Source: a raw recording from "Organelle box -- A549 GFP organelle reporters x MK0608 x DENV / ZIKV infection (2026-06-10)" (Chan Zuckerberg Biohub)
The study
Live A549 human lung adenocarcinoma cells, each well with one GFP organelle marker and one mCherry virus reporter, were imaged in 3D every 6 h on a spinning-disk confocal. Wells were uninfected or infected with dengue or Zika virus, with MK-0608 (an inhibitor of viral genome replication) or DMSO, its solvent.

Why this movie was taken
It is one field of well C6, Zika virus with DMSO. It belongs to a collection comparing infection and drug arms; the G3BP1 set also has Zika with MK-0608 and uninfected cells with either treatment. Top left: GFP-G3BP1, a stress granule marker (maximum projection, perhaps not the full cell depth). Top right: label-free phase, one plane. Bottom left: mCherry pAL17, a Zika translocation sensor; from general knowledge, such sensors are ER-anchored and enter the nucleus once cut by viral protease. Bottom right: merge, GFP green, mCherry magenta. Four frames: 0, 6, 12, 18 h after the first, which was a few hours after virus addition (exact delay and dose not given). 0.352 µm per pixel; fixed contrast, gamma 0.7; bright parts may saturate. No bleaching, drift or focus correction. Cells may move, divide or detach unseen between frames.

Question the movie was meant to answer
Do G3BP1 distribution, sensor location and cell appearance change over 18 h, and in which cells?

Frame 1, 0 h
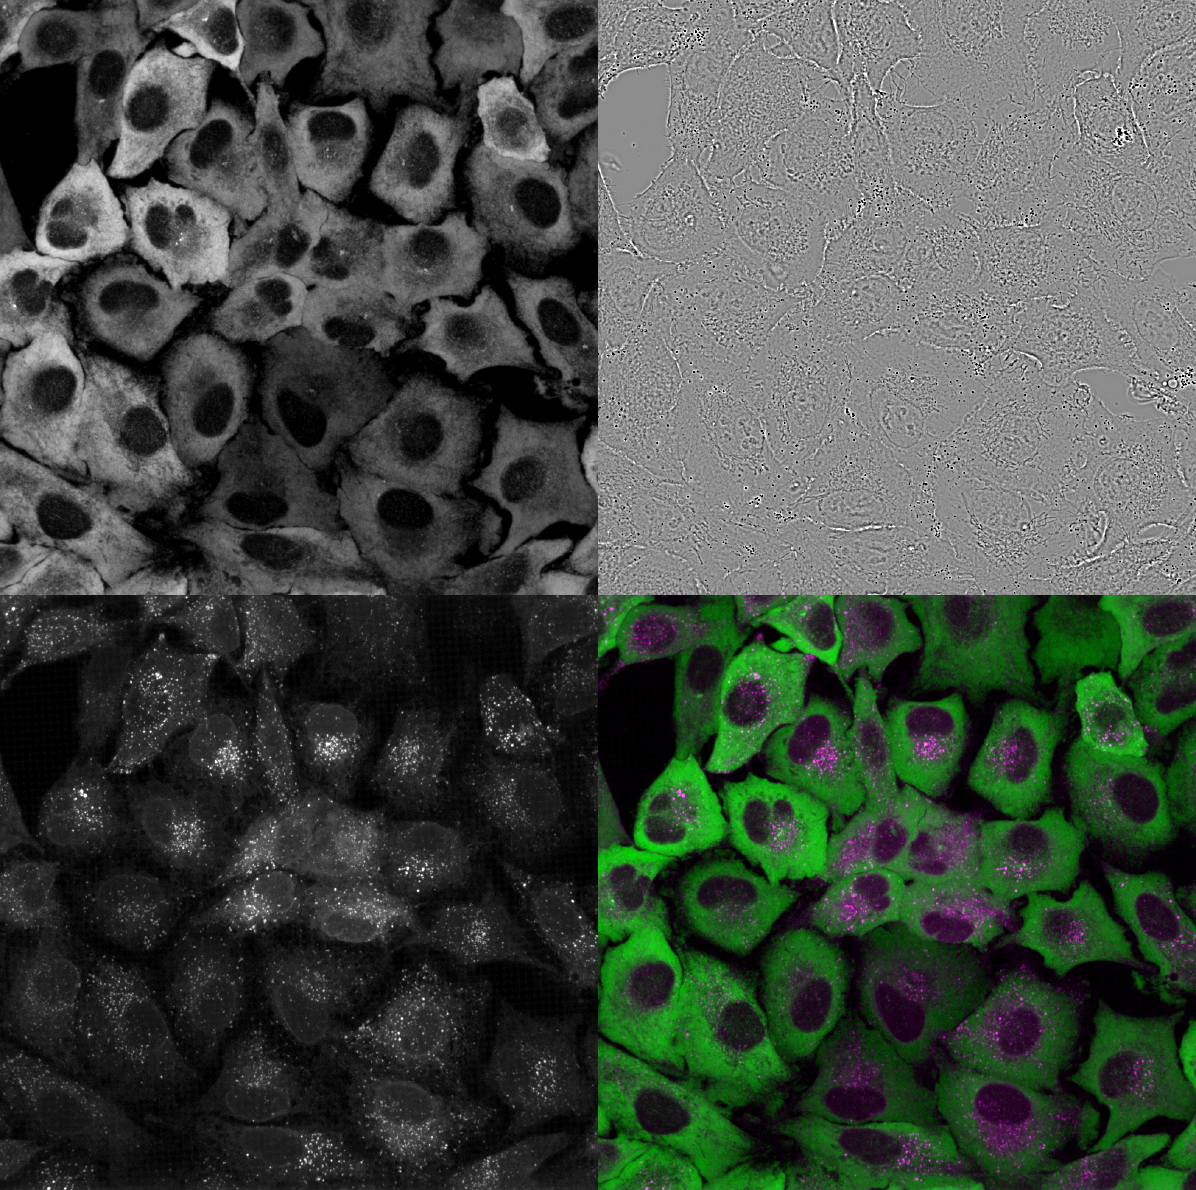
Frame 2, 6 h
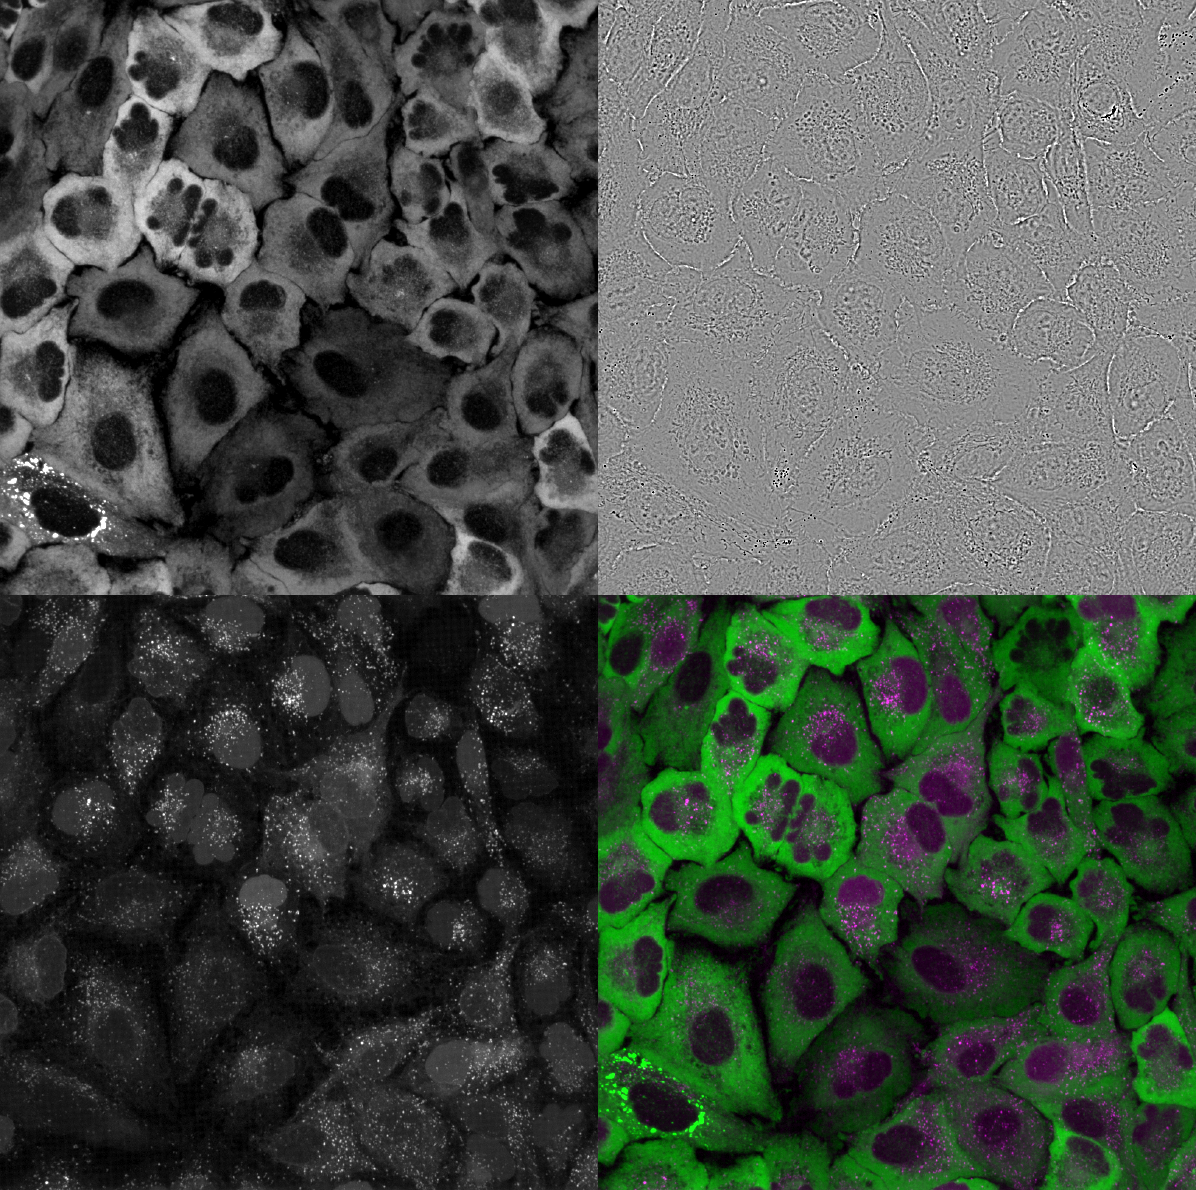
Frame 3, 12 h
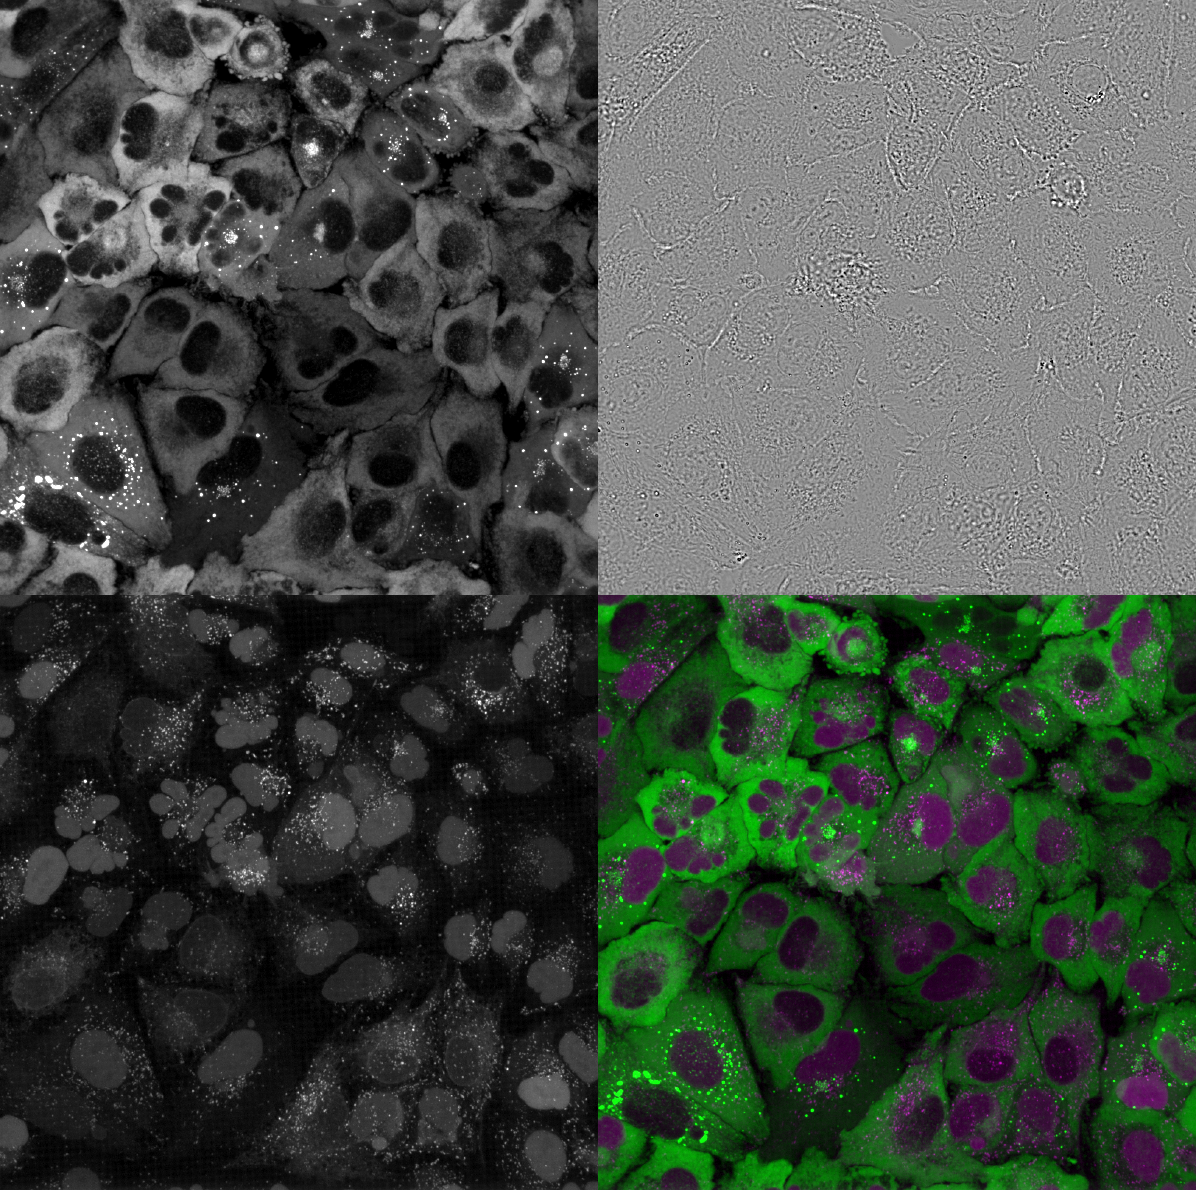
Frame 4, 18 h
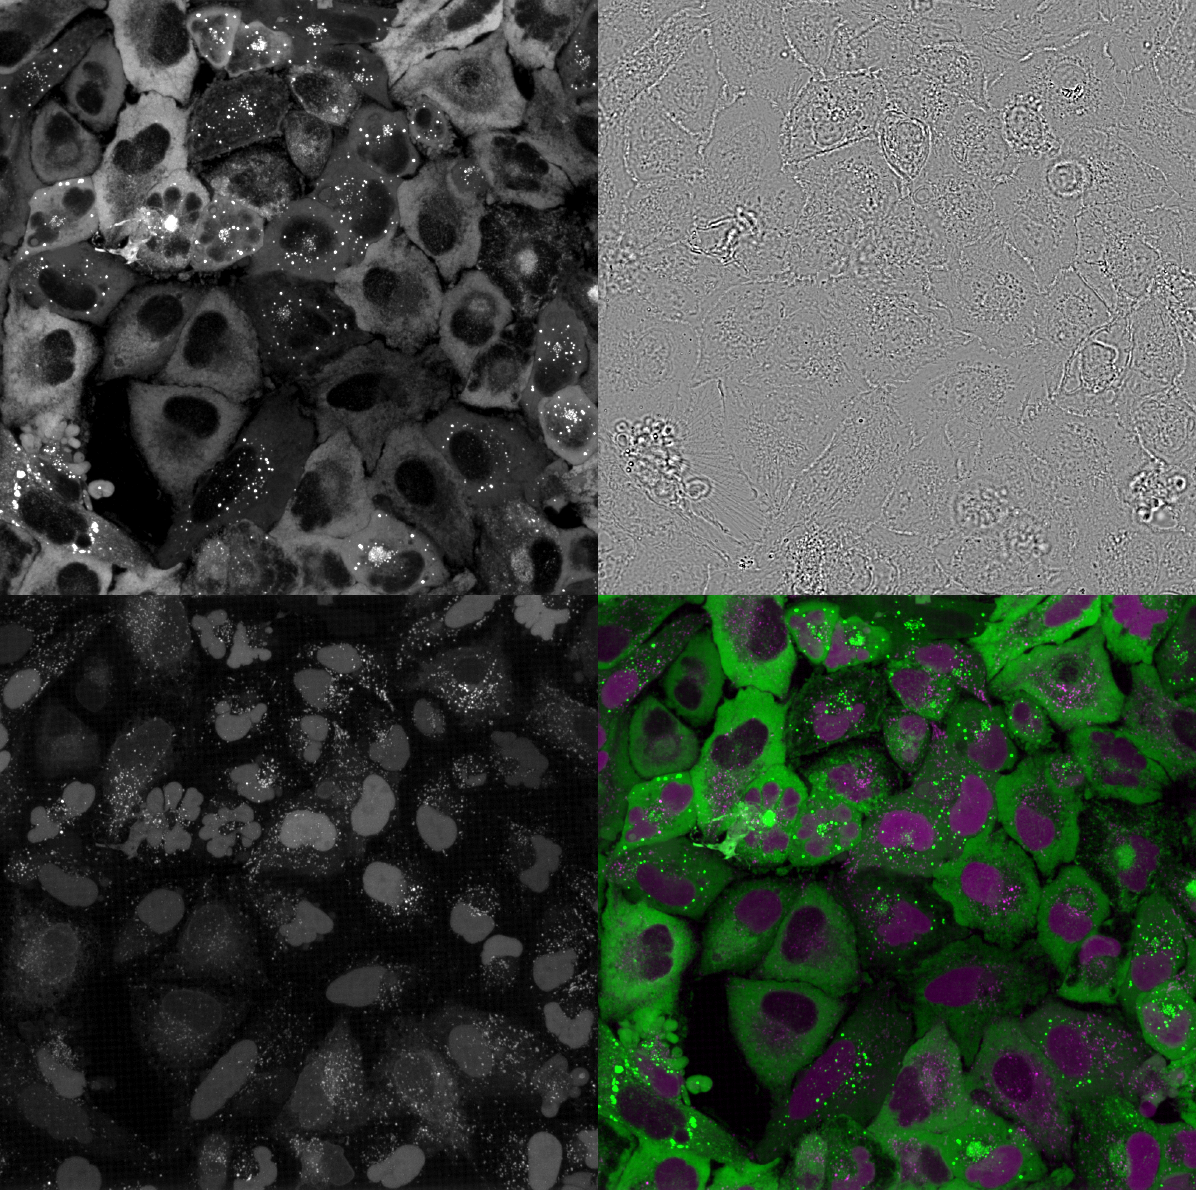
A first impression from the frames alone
Two kinds of G3BP1 assembly in the same cell: a juxtanuclear cluster of fine grains and larger, round, separate foci that become prominent later. Seen: at 12 h several cells have a compact grainy cluster beside or in a nuclear hollow, plus a few larger round foci farther out. In the cell below the triangular cell, the fine cluster is obvious at 12 h, but at 18 h round foci line the nucleus and the cluster is no longer evident. In the central pair, scattered foci are far more numerous at 18 h, some still with a fine-grained centre. Inference: these may be distinct condensates, or an ordered change in which grains form at the microtubule-organizing centre and then fuse or disperse. A switch from translation-arrest granules to RNase L bodies is another possibility. Two frames cannot establish conversion, and projection can merge grains.

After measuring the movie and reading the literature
Two G3BP1 granule patterns in one infected cell
In many Zika-infected lung cells in this one well, the stress-granule protein G3BP1 forms a tight cluster of grains beside the nucleus along with bright separate dots farther out, but whether these are two different kinds of granule is untested.

The deciding tests, staining for viral RNA, ER, centrosome and PABPC1, z-stacks, and RNase L knockout, cannot be run on these movies. What can be shown is a pattern. In a shuffled sample of foci-bearing groups from four fields of one Zika-infected well, 20 of 31 had a compact cluster of G3BP1 grains beside the nucleus together with separate round foci; 5 were ambiguous and 6 had none. In one field treated with the replication inhibitor, 0 of 7 had it. One uninfected field showed none. Scoring was by eye and not fully blind, and each condition is a single well.

Are the grains really finer? This is not established. Peak amplitude in the core is lower only when weak detections are excluded; the first fit put core peaks higher, the loosest later cut found no difference, and fitted width and integrated signal are not smaller in the core. Pooled intensities show no second class. The better evidence is a packing test: piling a cell's own outer foci into the core, matched for total signal, gives a rougher picture than the real core in 60 of 67 measurements, or 52 to 55 of 69 when weak foci are included. Between 20 of 67 and 30 of 69 are not individually distinguishable, and the measured cells were picked for having clusters. Projection of limited depth, defocus, size reduction and saturation could still contribute.

Does the cluster turn into foci? In ten pairs matched by eye between 12 and 18 h, a cluster was present at both times in eight. The dim cell named by the first reader lost it, and one other cell had only a looser group earlier. At least two retained clusters look coarser later. So wholesale replacement is not the usual course in these pairs, while gradual coarsening or change in single cells remains possible. Bright detections in the main field rose from 10 to 72, 301 and 435.

The most likely reading, an inference, is one family of antiviral granules in two surroundings. A549 cells make small round RNase L-induced bodies on dsRNA, and Zika gathers its replication vesicles at the microtubule-organising centre, in a compartment that dents the nucleus. Against this, G3BP1 was reportedly not enriched at Zika replication organelles in RNase L-knockout A549 cells, although stress granule proteins were placed at replication sites in Huh7.

The record reports none of this. The nearest paper opened, PMC10830107, describes A549 granule types but, in the passages read, not this combined arrangement; published images were not viewed. Two chemically distinct assemblies remain unproven.

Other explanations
1. Two condensates of different composition or growth control (about 18%). For: outer foci packed together do not reproduce most cores. Against: single pooled mode; integrated grain signal not smaller. No composition data.
2. Projection, focus or excerpting (about 17%). A cluster lying partly outside the projected depth would look dim and smooth; size reduction merges grains; saturation compresses foci. The null test handles max or summed overlap and clipping, not defocus or missing depth. Not excluded.
3. Ordered change, cluster to foci or grains coarsening in place (about 12%). For: the dim cell; another cell with a loose fine group at 6 h and only foci later; rising focus number; at least 2 clusters coarser at 18 h. Against whole replacement: cluster at both times in 8 of 10 pairs; both parts already together in 4 of 8 foci groups at 6 h. Foci-based sampling cannot find cluster-only cells, so 'cluster first' is not tested.
4. Overexpressed GFP-G3BP1 gathering at the centrosome, enhanced by infection (about 6%): uninfected cells show single juxtanuclear specks.
5. mCherry bleed-through (about 2%): core pixel correlation -0.02, shifted control -0.01.

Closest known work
Nearest, opened: PMC10830107: A549 form RLBs on dsRNA; ZIKV-infected RNase L-knockout cells form PABPC1-positive stress granules without G3BP1 enrichment in replication organelles. Left as new: a juxtanuclear G3BP1 grain cluster together with outer foci, live.
Others opened. All were read as passages around search words, no figures viewed:
PMC7008361: RLBs small, round, fusing; stress granules can shrink to RLB size. dsRNA, no virus.
PMC13288479: ZIKV/WNV vesicles cluster at the MTOC in A549; G3BP1 granules in about 30% of WNV-infected cells. G3BP1 cluster not in passages read.
PMC8699624: ZIKV toroidal viroplasm and concave nucleus, SNB19 cells. No G3BP1 passage returned.
PMC6613768: ZIKV, Huh7; stress granule proteins at replication sites; about 10% of infected cells with TIA-1 foci.
PMC13336449: ZIKV in A549, sfRNA in P-bodies and RLBs; juxtanuclear signal masked out.
PMC11234502: review, RLBs in flavivirus infection.
PMC8177694: replication despite RNase L.
Not opened: PMC12282152 (abstract): an arterivirus recruits G3BP1 to replication sites. A primary paper on sfRNA in RLBs, cited by the review, was not found.

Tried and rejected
Automatic neighbour-count v intensity test: no negative relation, but contaminated by cell edges, texture and saturation. Multi-Gaussian fits: amplitude result changes sign or vanishes with looser cuts, so 'dimmer grains' is not claimed as robust. Bright-only null test repeated with weak foci and summed overlap; effect smaller but kept. Automatic cluster counter fired over 90 times in every frame, uninfected included: rejected. Fill score did not separate arms (5 of 6 D6 groups at 18 h also scored at least 0.5): only its group counts are used. Replaced by shuffled scoring by eye. The fit centre for the dim 12 h cell missed the cluster, so its fit values are not used. Bleed-through not found.

